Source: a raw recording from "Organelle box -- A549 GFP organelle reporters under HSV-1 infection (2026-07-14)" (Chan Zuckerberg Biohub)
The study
Live A549 human lung adenocarcinoma cells, each well carrying one GFP-tagged organelle marker, are left uninfected or given mCherry-tagged herpes simplex virus 1 (HSV-1) at MOI 3 and imaged on a spinning-disk confocal every 3 h.

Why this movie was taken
It is one of 32 infected fields (wells C6, D6) with this marker; 17 uninfected fields (A6, B6) are controls. It was not chosen for what it shows and may be uneventful. Four panels show one field: top left, GFP-tagged ATP1B3 (plasma membrane marker), a maximum projection that may not span the cells' whole depth; top right, label-free phase reconstructed from brightfield, one plane; bottom left, the virus's mCherry, which fills infected cells, one plane; bottom right, Hoechst (DNA), one plane. Six frames, at 0, 3, 6, 9, 12 and 15 h after virus was added; 0.351 µm per pixel. Cells can move, divide or detach unseen between frames. Fluorescence has fixed contrast and gamma 0.7; the brightest parts can saturate. Bleaching, drift and focus are uncorrected.

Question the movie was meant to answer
Over 15 h after HSV-1 is added, do the ATP1B3 signal, cell shape, nuclei and viral mCherry signal change, and if so when and in which cells?

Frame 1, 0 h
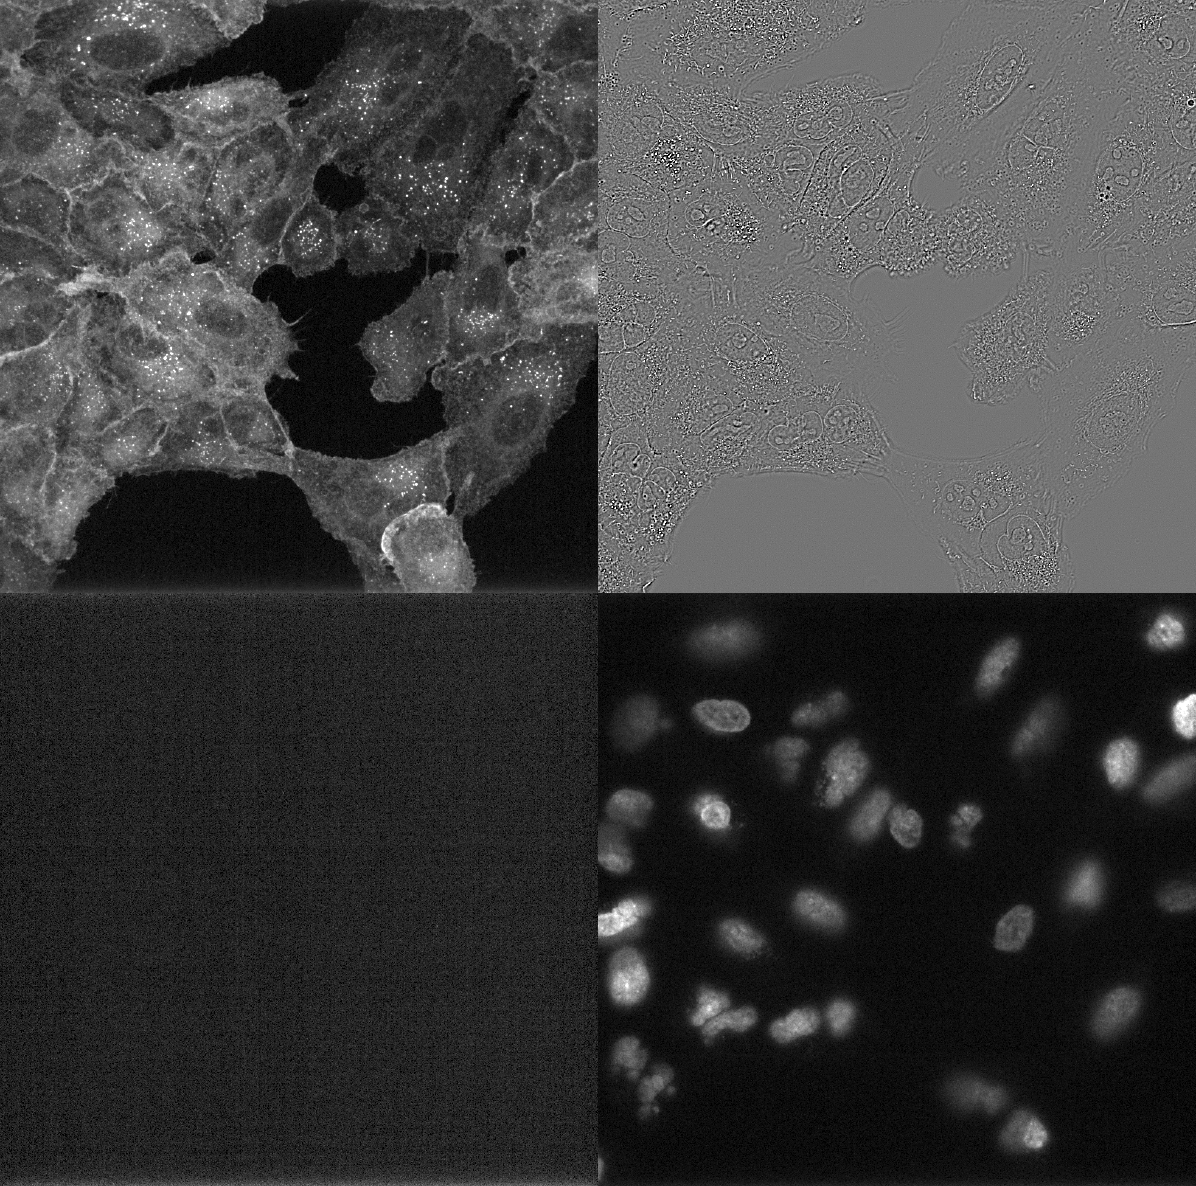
These A549 lung epithelial cells are growing as a spread, subconfluent sheet, and HSV-1 has only just been added. ATP1B3 is the β3 subunit of the Na⁺/K⁺-ATPase; β subunits escort the catalytic α subunit out of the ER to the plasma membrane, where the pump maintains the ion gradients behind membrane potential and cell volume. ATP1B3 accordingly outlines cell contacts, spiky free margins and a ruffled edge on one compact cell. It also fills bright puncta clustered near the nuclei, probably endosomes, lysosomes or Golgi-derived carriers, though no second marker identifies them.

From other work, HSV-1 fuses with the cell, sends its capsid to a nuclear pore, and expresses its genes in a cascade while building replication compartments that remodel the nucleus. At MOI 3, most cells should receive virus if the titre holds for A549. The experiment asks whether pump distribution and cell shape change as that program runs.

No cell yet shows mCherry above noise, as expected before viral gene expression. The cells are flat and adherent, with clear nucleoli and granular cytoplasm. Several nuclei are already lobed or fragmented-looking, so such shapes cannot later be credited to the virus by themselves.

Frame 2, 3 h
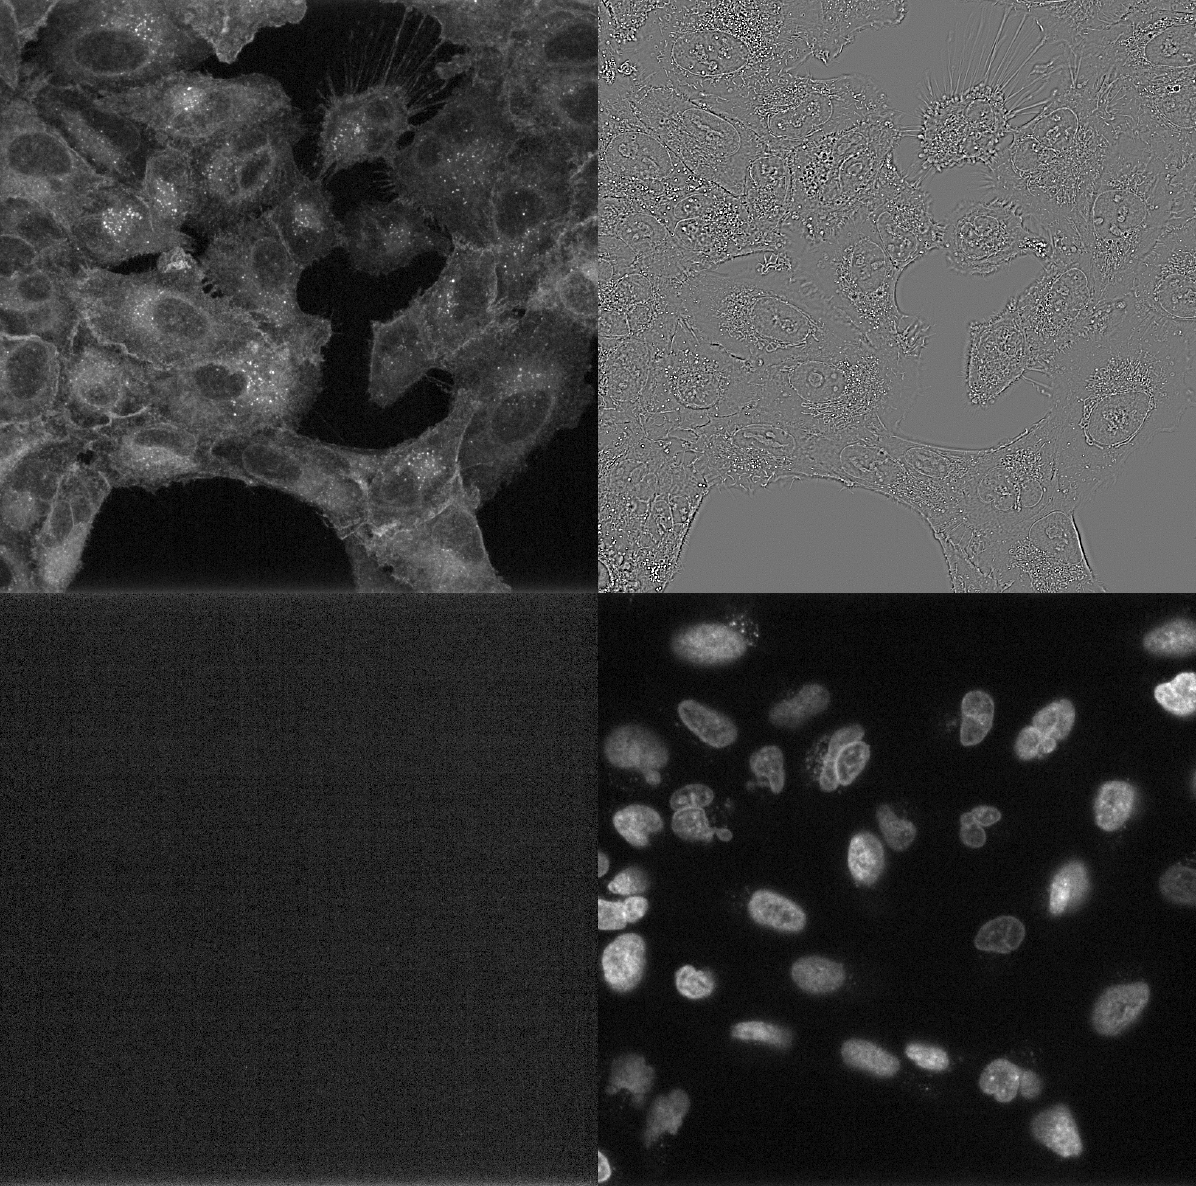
The cells are still in the silent phase of infection, if infected: no mCherry rises above noise, which means too little reporter has accumulated to detect, not that virus failed to enter. The sheet is mobile meanwhile. One broad cell bordering the upper gap has pulled in to a compact, granular body, leaving long ATP1B3-coated retraction fibres on the substrate it vacated. The compact ruffled cell at the lower edge appears to have flattened, and the sheet as a whole covers at least as much ground as before (about 78% of the field, then 84%). That fits ordinary A549 migration and spreading better than uniform virus-driven rounding, though an early viral or handling effect on the retracted cell cannot be excluded.

ATP1B3 puncta and contact lines are weaker, and faint rims now outline some nuclei, probably pump subunit in the ER and nuclear envelope. The signal per area of cell has dropped by about 29%, against 5–10% in three uninfected fields, so bleaching explains only a part. Nuclei are also sharper, here and in an uninfected field, so a focus shift may contribute and an early fall in pump supply is only a possibility. That sharpness shows several nuclei that looked fragmented are lobed or deeply cleft with smooth outlines, not clearly breaking up.

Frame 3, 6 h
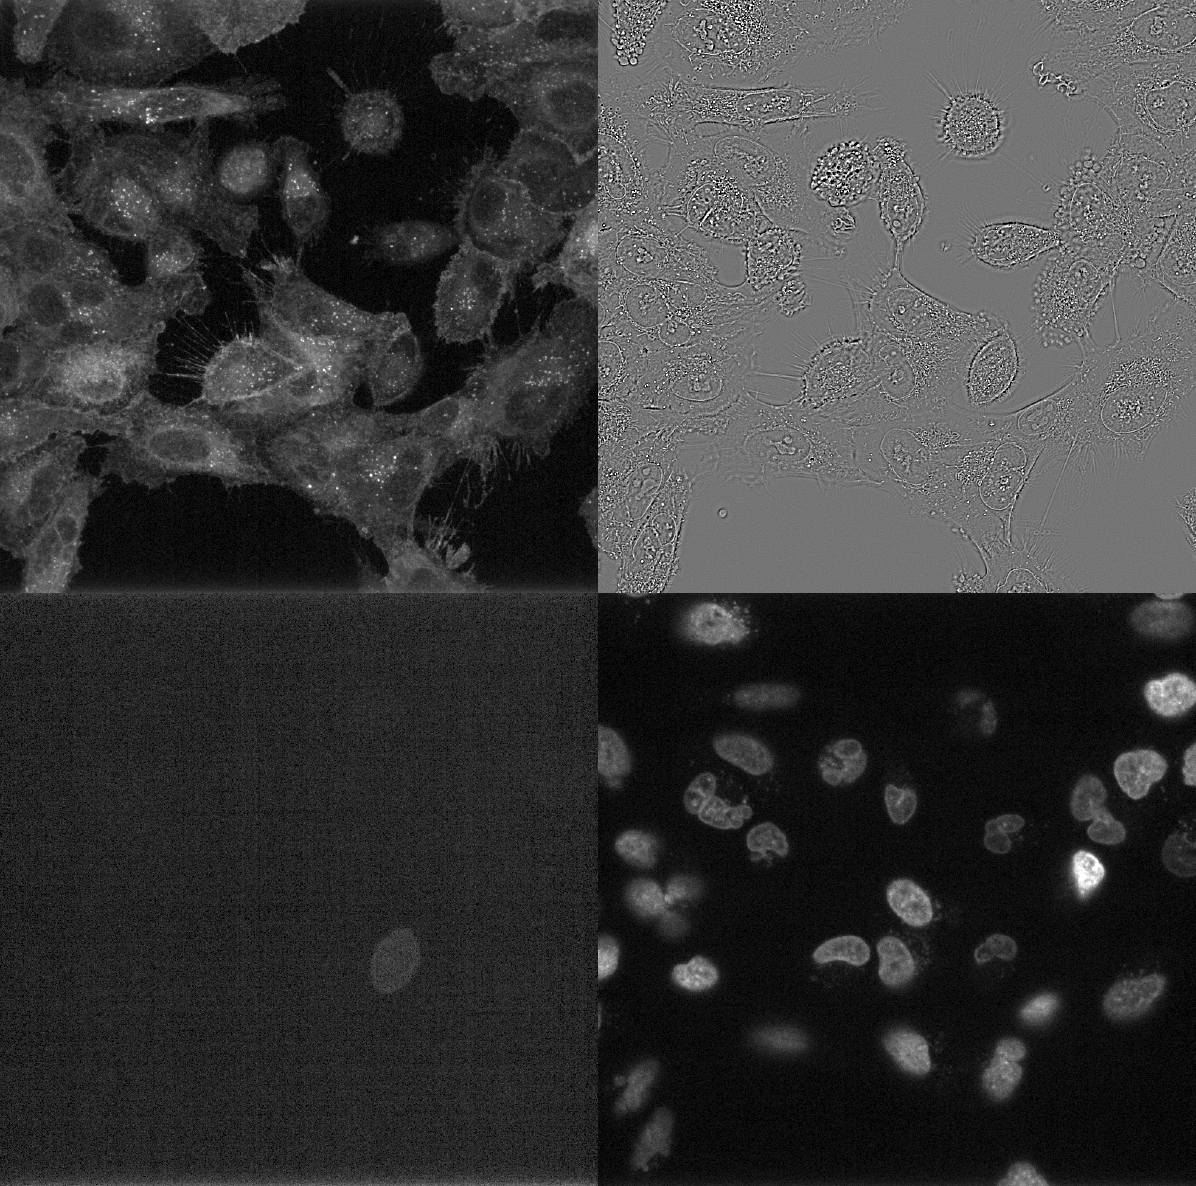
The first infected cell now reports itself. A cell beside the central gap, angular and spread at 3 h, has drawn into a smooth oval, and mCherry fills its body faintly and evenly, so viral gene expression there has passed the detection limit. Its ATP1B3 marks a compact outline, and its dim nucleus is indented.

Several cells around the central and upper gaps without clear mCherry have also rounded or become spindle-shaped, opening the sheet, with long retraction fibres at some edges, while many neighbours stay spread. Uninfected sheets do the opposite over these hours, spreading until their gaps narrow or close, so migration or imaging stress alone is a poor explanation. HSV-1 is known to loosen adhesion and reorganise the cytoskeleton, and these may be infected cells whose reporter is still too weak.

The upper-gap cell seen retracting at 3 h is now nearly spherical and may carry a trace of mCherry at the edge of detection, which makes ordinary migration a weaker explanation there too. Its Hoechst is reduced to faint patches, suggesting chromatin rearrangement or a nucleus lifted out of plane. ATP1B3 contact lines vanish where cells separate and puncta persist, but the marker per area of cell is now about 43% below its starting level, against 11–22% in uninfected fields. Most of the fall is therefore infection-linked, and it is under way before most cells show reporter.

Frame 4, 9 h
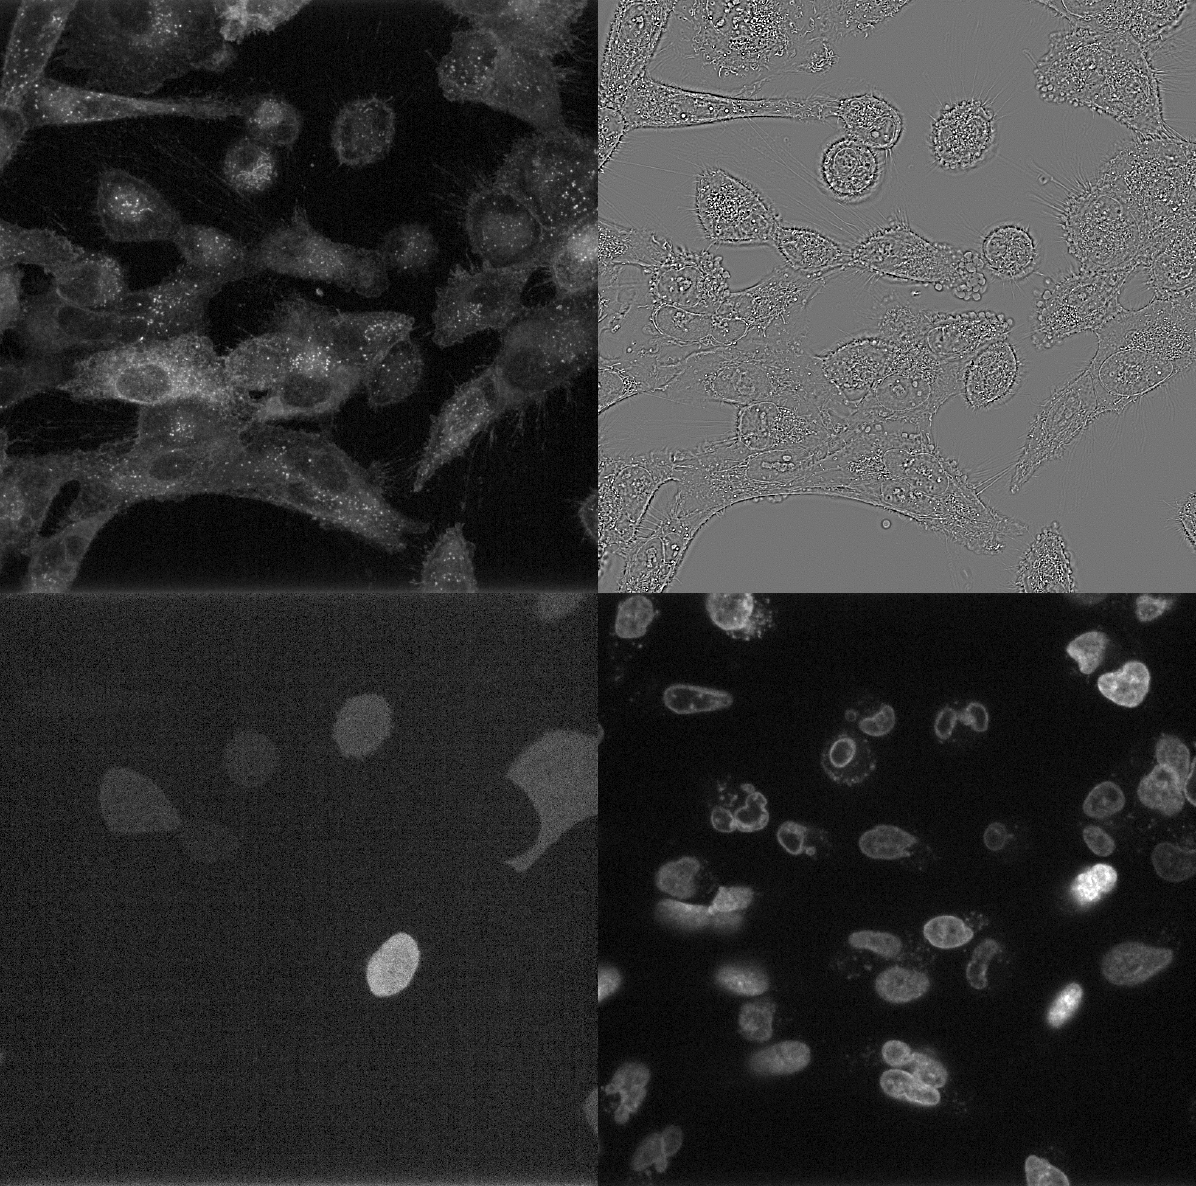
Infection is now visible in several cells, out of step with one another. The first mCherry cell has brightened about sevenfold, and the spherical upper-gap cell, two compact cells and a small round one around the gaps, a broad cell at the right margin and, only just, the upper spindle cell have crossed detection. Most of the lower sheet is still negative.

In most of the positive compact and round cells, DNA has shifted to the nuclear rim, leaving dim interiors; the upper-gap cell has two such rings. The still faint spindle cell has a sharp rim, so chromatin has already moved when reporter is barely detectable. That supports chromatin rearrangement over a focus effect, and uninfected nuclei rarely look like this. In other work chromatin marginalises as HSV-1 replication compartments expand (PMC6832731), probably the cause here. A newly rounded cell by the central gap and the right-margin cell's neighbour have weaker rims and no clear mCherry, so nuclear change may precede detectable reporter.

Rounding often accompanies infection here, supporting the 6 h suspicion, but the right-margin cell is positive while still spread. ATP1B3 persists on cell edges and in clustered internal puncta, yet has fallen about 57% per area of cell against 20–24% in uninfected fields, and mCherry-negative cells have lost as much as positive ones.

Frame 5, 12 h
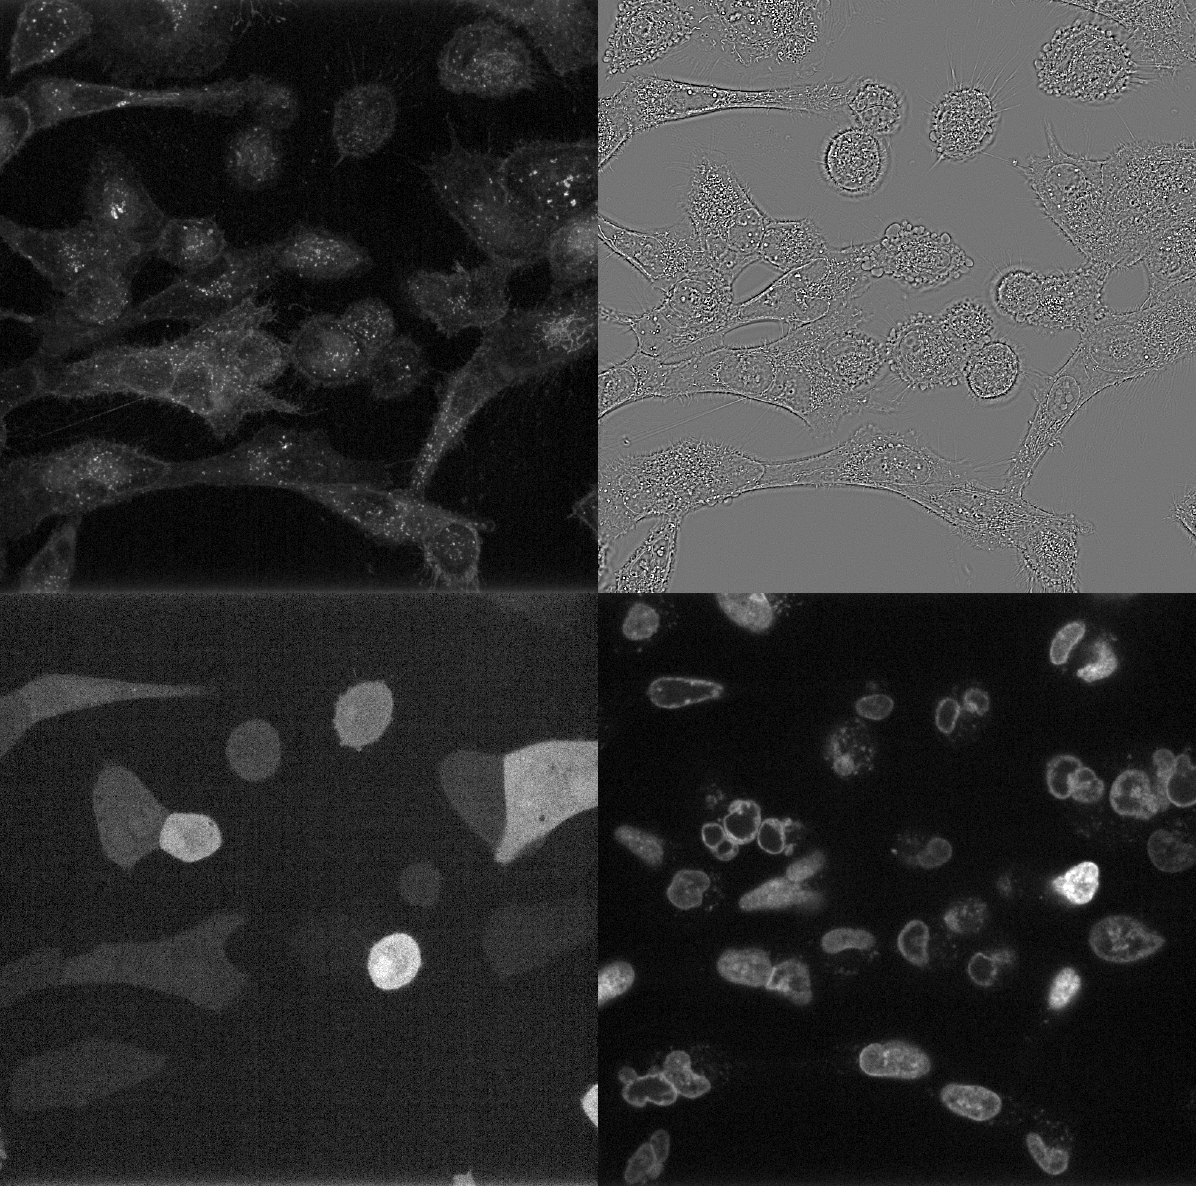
Infection is now spreading through the viral programme in most parts of the field, still asynchronously. Cells positive at 9 h have accumulated more mCherry, the first nearing saturation, and the smaller compact cell has overtaken its partner. The upper spindle cell, barely detectable at 9 h, is about ten times brighter. The newly rounded cell by the central gap and the right-margin cell's neighbour, weakly rimmed and negative at 9 h, now show mCherry, modest support for nuclear change before detectable reporter. A blebbing cell beside the first-positive one likewise has a sharp crescent of rim DNA with only a trace of mCherry. The compact pair's DNA forms sharper rings around emptier interiors, consistent with replication compartments still expanding.

The right-margin cell's neighbour and several lower-sheet cells are positive while spread, so rounding is not required for reporter expression. Conversely, a blebbing central cell and a newly rounded upper-right cell lack clear mCherry; early infection or stress could explain them.

ATP1B3 is dimmer in positive and negative cells alike, about 69% below the start per area of cell while uninfected fields have lost 18–25%, so bleaching cannot be the main cause. Incoming HSV-1 particles deliver the vhs nuclease, which cleaves host mRNA before viral genes are expressed (PMC7925104); failing pump replacement could therefore reach reporter-negative cells too, but that is a guess. Puncta persist, and one faintly positive right-hand cell has juxtanuclear ATP1B3 threads, perhaps tubulated Golgi or endosomes.

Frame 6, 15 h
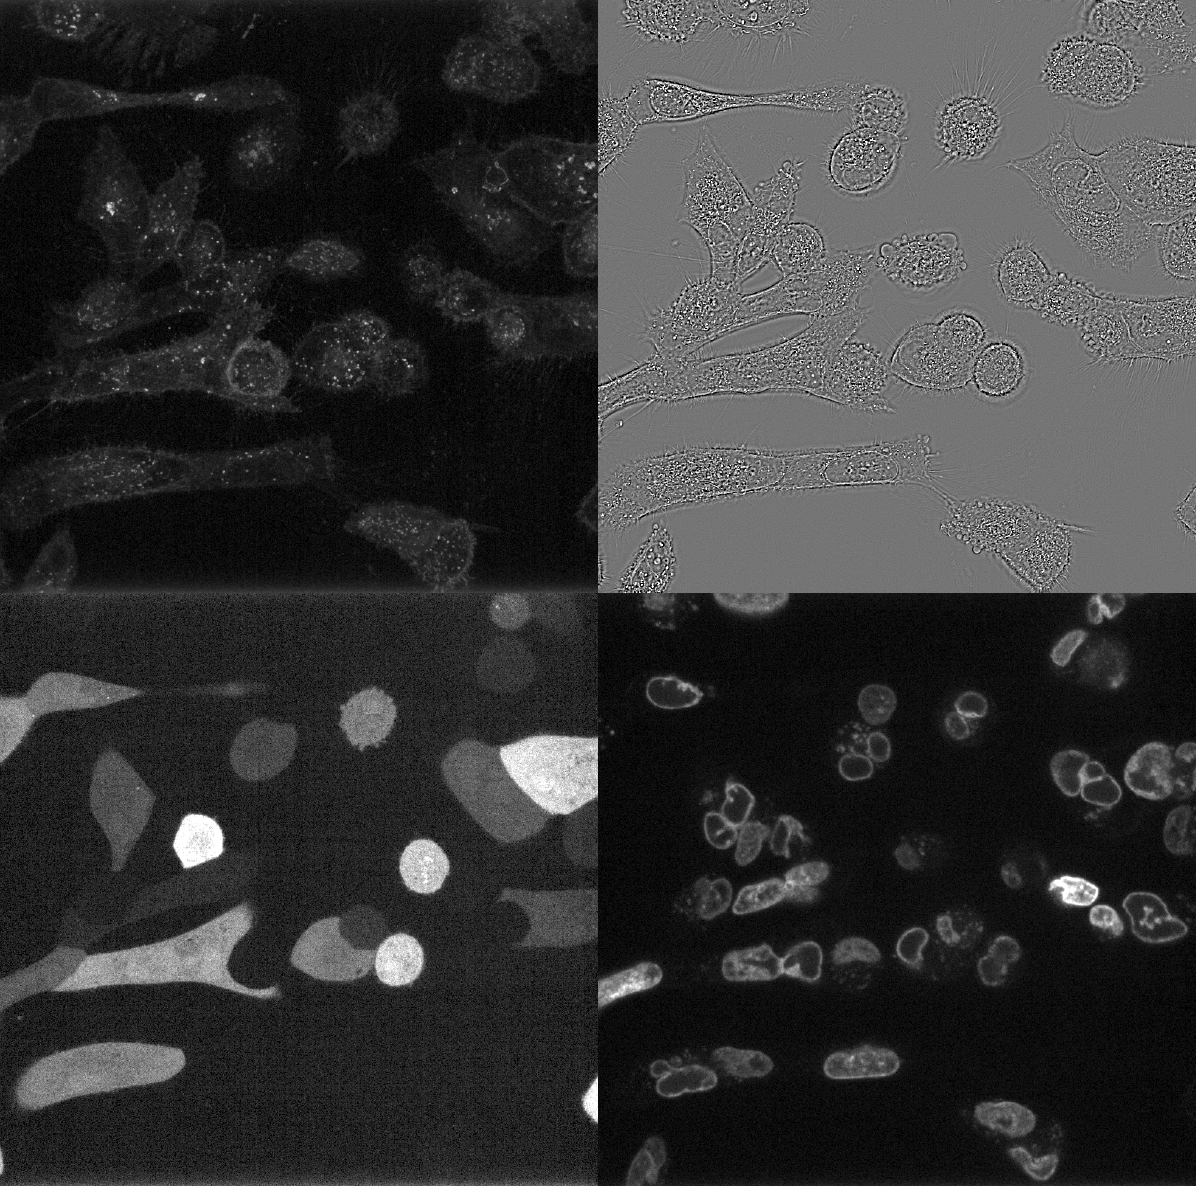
Viral expression is now accelerating in the lower sheet, while some earlier-positive cells have levelled off. The elongated central cell and its lower neighbour, barely positive at 12 h, have brightened eight- to ninefold, and the small cell that rounded by the central gap, now against the right-hand cells, has jumped to near the brightest. The spherical upper-gap cell has gained only about a quarter and the larger compact cell and the small round one even less, so reporter level is not simply time since onset. Single cells elsewhere also differ in when and how fast HSV-1 genes come on, and many exposed cells abort (PMC6570482).

Marginated chromatin is spreading too. The blebbing cell beside the first-positive one, only traced with mCherry at 12 h, is now clearly positive with a sharper crescent of rim DNA, and the right-hand spread cell has a sharp rim around interior clumps, consistent with replication compartments expanding. The jumped cell shows only a small dim DNA patch in this plane, so bright reporter need not come with a visible ring. The blebbing central cell remains mCherry-negative, so stress or a blocked infection is likelier there.

Contacts keep failing: the lower sheet has narrowed to a strand, and a negative spindle cell appears to have retracted against its right-hand neighbour. The smaller compact cell's partner, however, has become angular, so rounding is not strictly one-way.

ATP1B3 per area of cell is about 76% below its starting level, against 22–29% in uninfected fields, so the loss is infection-linked. Puncta and edges persist, and the brightest outline rings a round mCherry-negative cell cupped by the elongated central cell, perhaps two membranes pressed together.

